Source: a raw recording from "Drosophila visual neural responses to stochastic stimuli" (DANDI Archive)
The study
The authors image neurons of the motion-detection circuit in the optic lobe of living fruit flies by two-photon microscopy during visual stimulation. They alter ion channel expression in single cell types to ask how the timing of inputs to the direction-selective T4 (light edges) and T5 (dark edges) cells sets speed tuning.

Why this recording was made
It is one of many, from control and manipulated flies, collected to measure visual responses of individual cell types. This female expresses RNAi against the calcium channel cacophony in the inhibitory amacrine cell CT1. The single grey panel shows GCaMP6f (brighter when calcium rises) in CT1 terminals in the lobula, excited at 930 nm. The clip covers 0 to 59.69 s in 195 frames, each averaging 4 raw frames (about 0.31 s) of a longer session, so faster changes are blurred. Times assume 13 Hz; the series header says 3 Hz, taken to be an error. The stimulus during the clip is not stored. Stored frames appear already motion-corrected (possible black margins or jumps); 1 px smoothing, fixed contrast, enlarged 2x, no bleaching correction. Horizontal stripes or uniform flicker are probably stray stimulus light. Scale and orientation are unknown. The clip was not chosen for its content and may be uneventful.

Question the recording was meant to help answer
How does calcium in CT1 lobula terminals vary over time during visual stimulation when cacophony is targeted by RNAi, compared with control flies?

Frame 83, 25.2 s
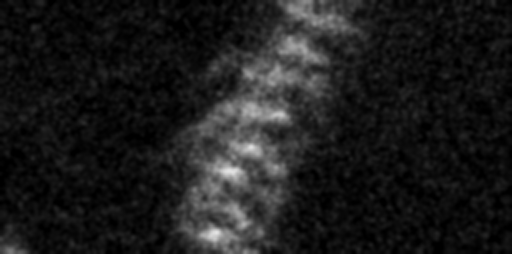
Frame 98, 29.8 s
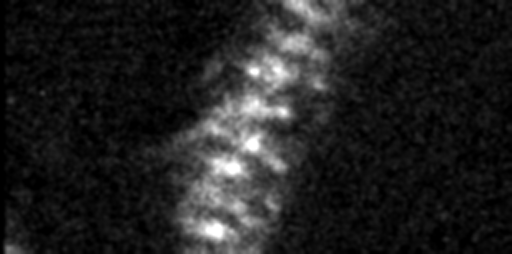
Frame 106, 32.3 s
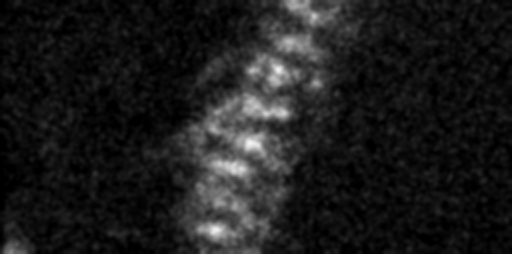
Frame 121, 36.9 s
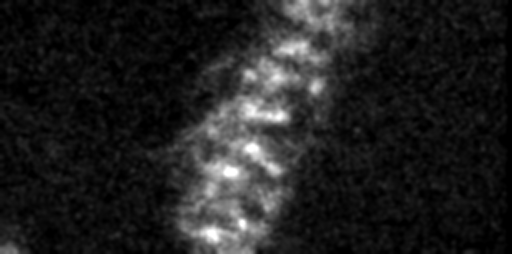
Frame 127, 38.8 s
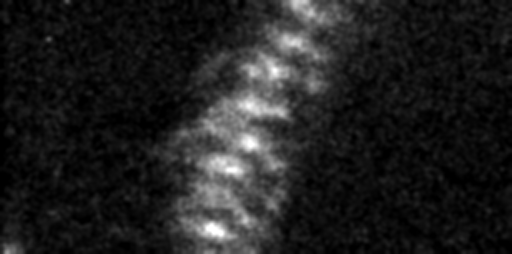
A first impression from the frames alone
Calcium response to an apparent stimulus seems to depend on how recently the row last fired, as if the shared event has a refractory period. Seen: large rises start with flicker near 13.4, 43.9 and 54.1 s, each about 8-10 s after the previous rise began. At the onsets near 23.5 and 33.7 s, only about 3-4 s after a rise that began between presentations (20.5 and 29.4 s), the onset adds just a small hump. The weak responses to presentations 3 and 4 are then followed by strong, mistimed rises near 29.4 and 36.1 s. Known: calcium channels inactivate, synapses depress, and calcium-activated or slow potassium conductances outlast calcium. Inference: the row may behave like a regenerative or network event that needs several seconds to recover, so the stimulus triggers it only when it is ready. Averaging aligned to stimulus onset would then mix full, failed and late events, and could look like a small or slow response in the knockdown. The simplest alternative is that presentations 3 and 4 had different content.

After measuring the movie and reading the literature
Uneven flicker responses in fly cell; refractoriness unproven
In one fly with a calcium-channel knockdown, an inhibitory visual cell gave a large calcium rise at four of six flicker onsets and only a small prompt one at two, but pooled over four such flies the link to how recently the cell had fired is not statistically detectable and long rests often did not restore the large response.

The decisive tests come first. A recovery rule needs the full session with its stimulus log, many short-interval onsets and a behaviour record. None is available. The version that could be run does not support the rule: over 22 onsets in four cacophony-RNAi flies, 15 have a known previous rise, and prompt large responses follow 0 of 3 after less than 5 s, 5 of 7 after 5-10 s and 2 of 5 after longer (p=0.20; stricter threshold p=0.52). This is too small to exclude a necessary recovery, but 3 of 5 long rests failing shows that rest is not sufficient.

What is seen: CT1 is a wide-field inhibitory neuron whose lobula terminals supply T5. Stray light reveals flicker for about 5 s every 10.15 s. In this fly, four of six onsets evoke rises of 0.8-1.0 dF/F; two add 0.13-0.16, or about 0.24-0.54 after correcting for falling calcium, the larger value including a late rise. Large rises tested cover 18 of 18 terminals here; in other flies sharing is weaker, and patchy in one.

What weakens the finding: one of the two failures depends on calling a smaller rise at 21 s a firing. With a stricter threshold that failure follows 9.7 s of rest. Another fly gives only small steps after 9, 20 and 30 s of quiet; a third ignores an onset after 16 s.

Could processing have made it? Averaging four frames cannot create rises lasting seconds, but it hides their start and any spread along the row. The 60 s excerpt of an 890 s session leaves 7 of 22 onsets without a known previous rise. In-plane motion, saturation and duplicated frames are excluded as causes; movement in depth is not.

Stimulus content remains open. Two flies' signals resemble themselves four presentations later, yet stray light does not repeat on that cycle; it matches between flies at equal presentation number, suggesting one fixed sequence. At one shared presentation this fly responds strongly and another does not.

My reading (inference, about 55%): sporadic large rises that onset favours (7 of 12 within 2 s), on top of a small locked response present in some flies and absent in one. Cause is untested. Controls show none (0 of 2), but one would miss half of moderate events and the other shows no flicker schedule, so nothing is claimed about the knockdown.

The source paper could not be opened. The nearest opened work, PMC8371135, images CT1 but does not describe such events in the passages read. The useful residue is a caution: onset-aligned averaging mixes responses of very different size.

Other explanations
1. Recovery of several seconds as a necessary condition: about 15-20%. Test run: 22 onsets in 4 RNAi flies, 15 with a known previous rise. Prompt large rises follow 0 of 3 onsets at <5 s, 5 of 7 at 5-10 s, 2 of 5 at >=10 s (Fisher <5 s vs rest p=0.20). At the stricter threshold: 0 of 2, 3 of 7, 2 of 6 (p=0.52). A lower threshold gives 0 of 6 vs 7 of 12 (p=0.04), but it adds three noise-sized 'events' in other5. Recovery as a sufficient condition is contradicted: 3 of 5 (or 4 of 6) onsets after >=10 s fail. Intervals in main are regular (CV 0.16; p=0.007 with 3 s dead time) but not once a 5 s transient is allowed for (p=0.08).
2. Stimulus content: about 30% as a contributor. For: self-correlation peaks at four presentations in 2 flies (0.86, 0.93) and rises sort by presentation mod 4 (p=0.03, post hoc). Against: stray light does not repeat every four (0.165 vs 0.153 overall) and folded traces do not align between flies. Stray light matches at equal presentation number between flies (0.30 vs 0.15, 5 pairs, p=0.0002), suggesting a fixed sequence; main responds strongly to number 45 and other5 does not (one pair). Not excluded without the log.
3. Behavioural state or arousal as source of sporadic rises: about 30%, untested.
4. Overlap on falling calcium: contributes, not sufficient.
5. In-plane motion, stray light, saturation, splicing: under 5%. Depth motion untested.

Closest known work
Nearest opened: PMC8371135 (passages): calcium imaging of OFF-pathway inputs including CT1; CT1 carries ON and OFF information to T5; an octopamine agonist alters Tm9. Same cell and pathway; differs in having no cacophony knockdown and, in passages read, no sporadic large CT1 rises or history dependence. What is left as new: only the uneven, partly unlocked large CT1 rises under cacophony RNAi, with cause unknown.
PMC13449929 (passages): spontaneous bursts depress evoked responses in preterm human cortex, called refractoriness. Same logic, different system; the idea itself is not new.
PMC13643278 (passages): ion-channel distribution in fly optic lobe; suggests channel placement may matter in compartmentalised CT1. No CT1 events in those passages.
PMC10168698 (not opened; abstract): brain-wide activity change with walking; lead for the arousal rival.

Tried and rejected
My first tally by time since last rise (2/5, 4/8, 4/9) mixed unknown first intervals with known ones and counted late rises; replaced by a check. Pooled amplitude-recovery Spearman (0.45, p=0.04) mixes flies and censored intervals and uses increments on falling baselines; not relied on. In the 7-of-13 count two small other3 steps passed the detector and were left out by hand; a check removes that choice with a stricter threshold (7 of 12). Four-stimulus cycle: suggested, not supported. Pacemaker: lost when transient length is allowed for. 'Whole row' was counted only in main; pairwise r falls to 0.68, 0.39 and 0.18 in other2, other3 and other5, and other5's rise is patchy. First control ROI contaminated by flicker; replaced.

